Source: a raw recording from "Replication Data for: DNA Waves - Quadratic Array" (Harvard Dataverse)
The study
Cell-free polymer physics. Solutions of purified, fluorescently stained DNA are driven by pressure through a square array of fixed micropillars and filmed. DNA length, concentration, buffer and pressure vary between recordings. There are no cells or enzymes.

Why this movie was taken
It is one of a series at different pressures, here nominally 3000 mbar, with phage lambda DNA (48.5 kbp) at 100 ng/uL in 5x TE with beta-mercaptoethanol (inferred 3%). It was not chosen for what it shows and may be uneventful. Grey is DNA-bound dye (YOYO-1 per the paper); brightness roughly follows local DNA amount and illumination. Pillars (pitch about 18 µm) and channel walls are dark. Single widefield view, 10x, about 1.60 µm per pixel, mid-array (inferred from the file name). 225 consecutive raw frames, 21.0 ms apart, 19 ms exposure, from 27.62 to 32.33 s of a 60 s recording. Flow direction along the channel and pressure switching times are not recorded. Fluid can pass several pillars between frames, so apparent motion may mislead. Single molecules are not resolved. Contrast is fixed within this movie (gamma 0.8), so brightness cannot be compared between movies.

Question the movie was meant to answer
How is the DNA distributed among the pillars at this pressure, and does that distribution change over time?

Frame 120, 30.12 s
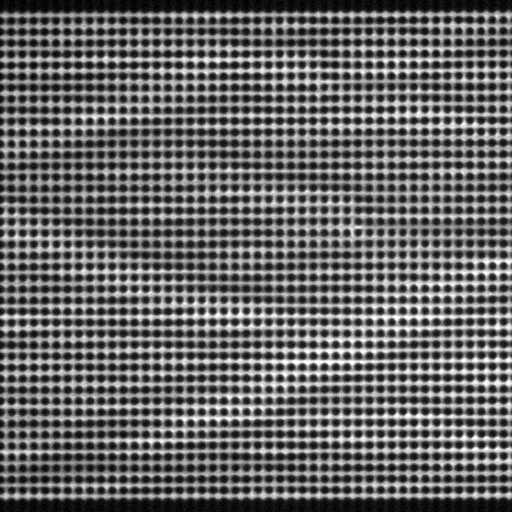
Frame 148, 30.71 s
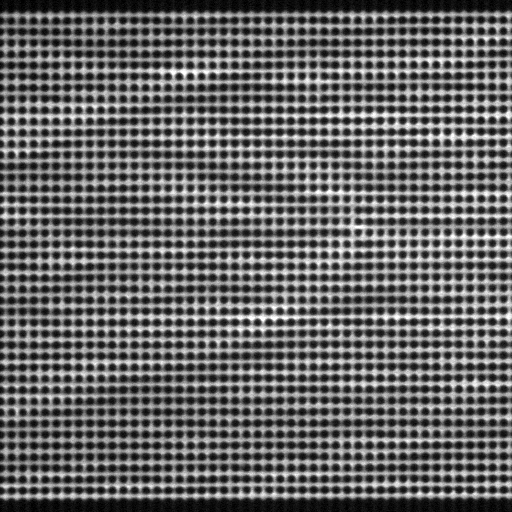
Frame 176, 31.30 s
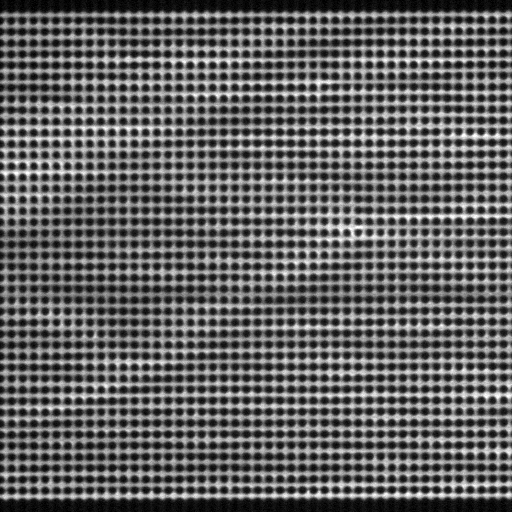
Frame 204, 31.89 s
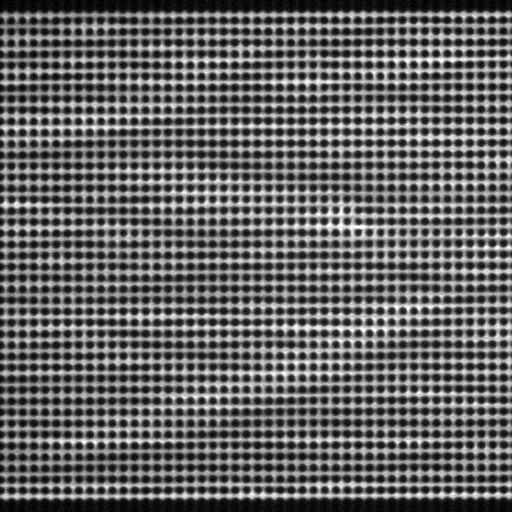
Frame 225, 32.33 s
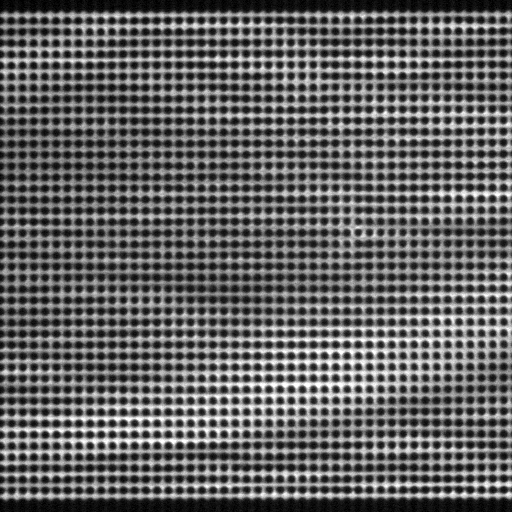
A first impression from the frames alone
Oblique DNA bands behave as gap-filling waves, outrun by lane fluid and faster along the rows when denser. Seen: DNA fills the gaps within rows along a coherent tilted front that sweeps sideways. The last band advances about 2 mm/s along the rows at first, then about 7 mm/s once dense and shallow. The faint band at 31.78-31.89 s stays near 2 mm/s. Lane streaks run at roughly 15 mm/s by estimate. Inference: the pattern is a wave of filling and emptying of slow fluid between pillars, with amplitude-dependent speed, probably elastic. A geometric alternative needs separating out: along-row speed equals sideways speed divided by the band's slope, so a band that flattens at constant sideways speed also appears to accelerate. Dense bands do seem to move more rows per exposure (two to three, against about one for weak ones), so geometry may not explain everything.

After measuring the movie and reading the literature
DNA bands move faster while denser
In one 4.7-second recording of DNA pushed hard through tiny pillars, slanted bright bands moved faster at moments when they were denser (in 12 of 13 tracked bands, 10 of 13 once slant is allowed for), but whether density causes the speed is untested.

The result rests on one 4.7 s excerpt at 3000 mbar with 13 tracked bands. It did not reproduce at 1500 mbar, the only other movie with bands, and no second 3000 mbar recording was on offer. Cause was not tested.

Pressure drives DNA between pillars. Most fluid runs in open lanes; the small gaps behind pillars are sheltered and usually dimmer. At 3000 mbar slanted bands appear in which those gaps fill with DNA, and the bands sweep sideways.

The first reader proposed that dense bands travel faster, and warned that a band which merely flattens would seem to accelerate along the rows. I measured normal speed, tilt and gap density. In 12 of 13 bands, speed and density rise and fall together; 10 of 13 after removing tilt. The densest third of frames moves at 1.68 mm/s and the faintest at 0.80, at nearly equal tilts. In the last band, normal speed triples before it branches, while the band steepens, the opposite of flattening. The relation survives tilt and row as covariates, thresholds, both edges, separate columns for speed and amplitude, and removal of every merged band. Constant-speed bands with exposure blur, put through the same tracker, return at most a tenth of the real coefficient. Contrast is per movie and fixed, so display scaling cannot create it; excerpting limits generality.

Against: whole bands split into denser and fainter do not differ significantly unless tilt is included. Concurrent bands compared in the same frame give no significant link. At 1500 mbar bands are weak and slow, about 0.23 mm/s, and the coefficient's interval includes zero. No bands are tracked at 800 mbar or below.

The best reading is a collective wave of DNA accumulating in and leaving dead zones, a process related papers describe. Density probably does not simply set speed: speed is simultaneous or a frame ahead, growing bands mostly outrun fading ones of equal density, and bands are faster where lanes ahead are DNA-poor. Local flow may drive both. Elastic origin is untested. That lanes outrun the bands is likely, since lanes at 522 mbar already move at about 5 mm/s, but it cannot be read at this frame rate.

The waves are the authors' own subject. Their nearest open paper, PMC10893274, does not give single-band speed against density in the passages I read; other elastic-wave papers tie speed to imposed flow. The linked Lab on a Chip paper could not be read, so priority is open.

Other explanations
1. Geometry only (flattening at constant sideways speed). Against: normal speed rises threefold before branching while tilt steepens; contrast keeps its coefficient with tilt included. Under 5%. Tilt does contribute independently (2.3 [1.2, 3.1]).
2. Tracking, threshold or exposure blur. Against: injected bands, which included blur, split columns, three thresholds, both edges, dropping merged bands. About 5%.
3. Position in the channel. Against: row and column coefficients include zero. About 5%.
4. Common driver: local or device-wide flow changes make bands both denser and faster. For: speed is simultaneous with or ahead of density; growing bands faster; lane depletion ahead. Against a device-wide form only: 15 concurrent band pairs do not share speed (raw r -0.31, residual -0.02), too few to settle. About 20%; can coexist with the best reading.
5. Recovery time since the last band. Against: longer waits precede weaker and, if anything, slower bands (rho -0.45 and -0.54, both p 0.09). About 5%.
6. Carriage of dense slugs by lane fluid. Against: sideways sweep; gaps fill more than lanes. Lanes at 522 mbar (about 5 mm/s) outrun weak bands at 3000 (about 2.4) and equal the densest third (4.9), but not the 7 mm/s peak. Higher lane speed at 3000 is inference and the 15 mm/s estimate is untested; the tracer test the first reader named cannot be run here. About 10%.

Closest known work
NEAREST: PMC10893274 (opened in part): same group, quadratic array, lambda DNA at 400 ug/mL. Same: device-scale slanted waves, accumulation and shedding in gaps, kymographs, fluctuations growing with flow rate. Left as new, in the passages read: normal speed of single bands against their own density at one pressure, with slant removed.
PMC10603618 (opened in part): triangular pillars. Same: wave passage as DNA accumulation; expects feedback on flow through local viscosity. Differs: no amplitude-speed relation in the passages read.
PMC6368571 (opened in part): elastic waves between two obstacles, dilute polyacrylamide. Wave speed rises with Weissenberg number, set by imposed flow; not single concentration bands.
PMC9852286 (opened in part): elastic-wave speed scaling with Weissenberg number in channel flow; same difference.
PMC9611613 (opened in part): instabilities and a wave peak in concentrated DNA in a DLD array; no speed-density relation seen.

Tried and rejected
Whole-component plane fits for two merged bands (r2 0.30 and 0.45) were left out of that regression. Direct lane velocimetry at 3000 mbar failed. Recovery interval rejected as cause. Filling of gaps ahead had no relation with speed (rho 0.03). Same-frame pairs: the denser band was faster in 11 of 15, rho 0.20, p 0.48, not significant. Opposite-tilt bands too few: 9 frames, rho -0.13. Side lead, not pursued: at 800 mbar the correlations show a regular pattern about 11 pitches long whose phase drifts slowly against the lane motion; aliasing not excluded.

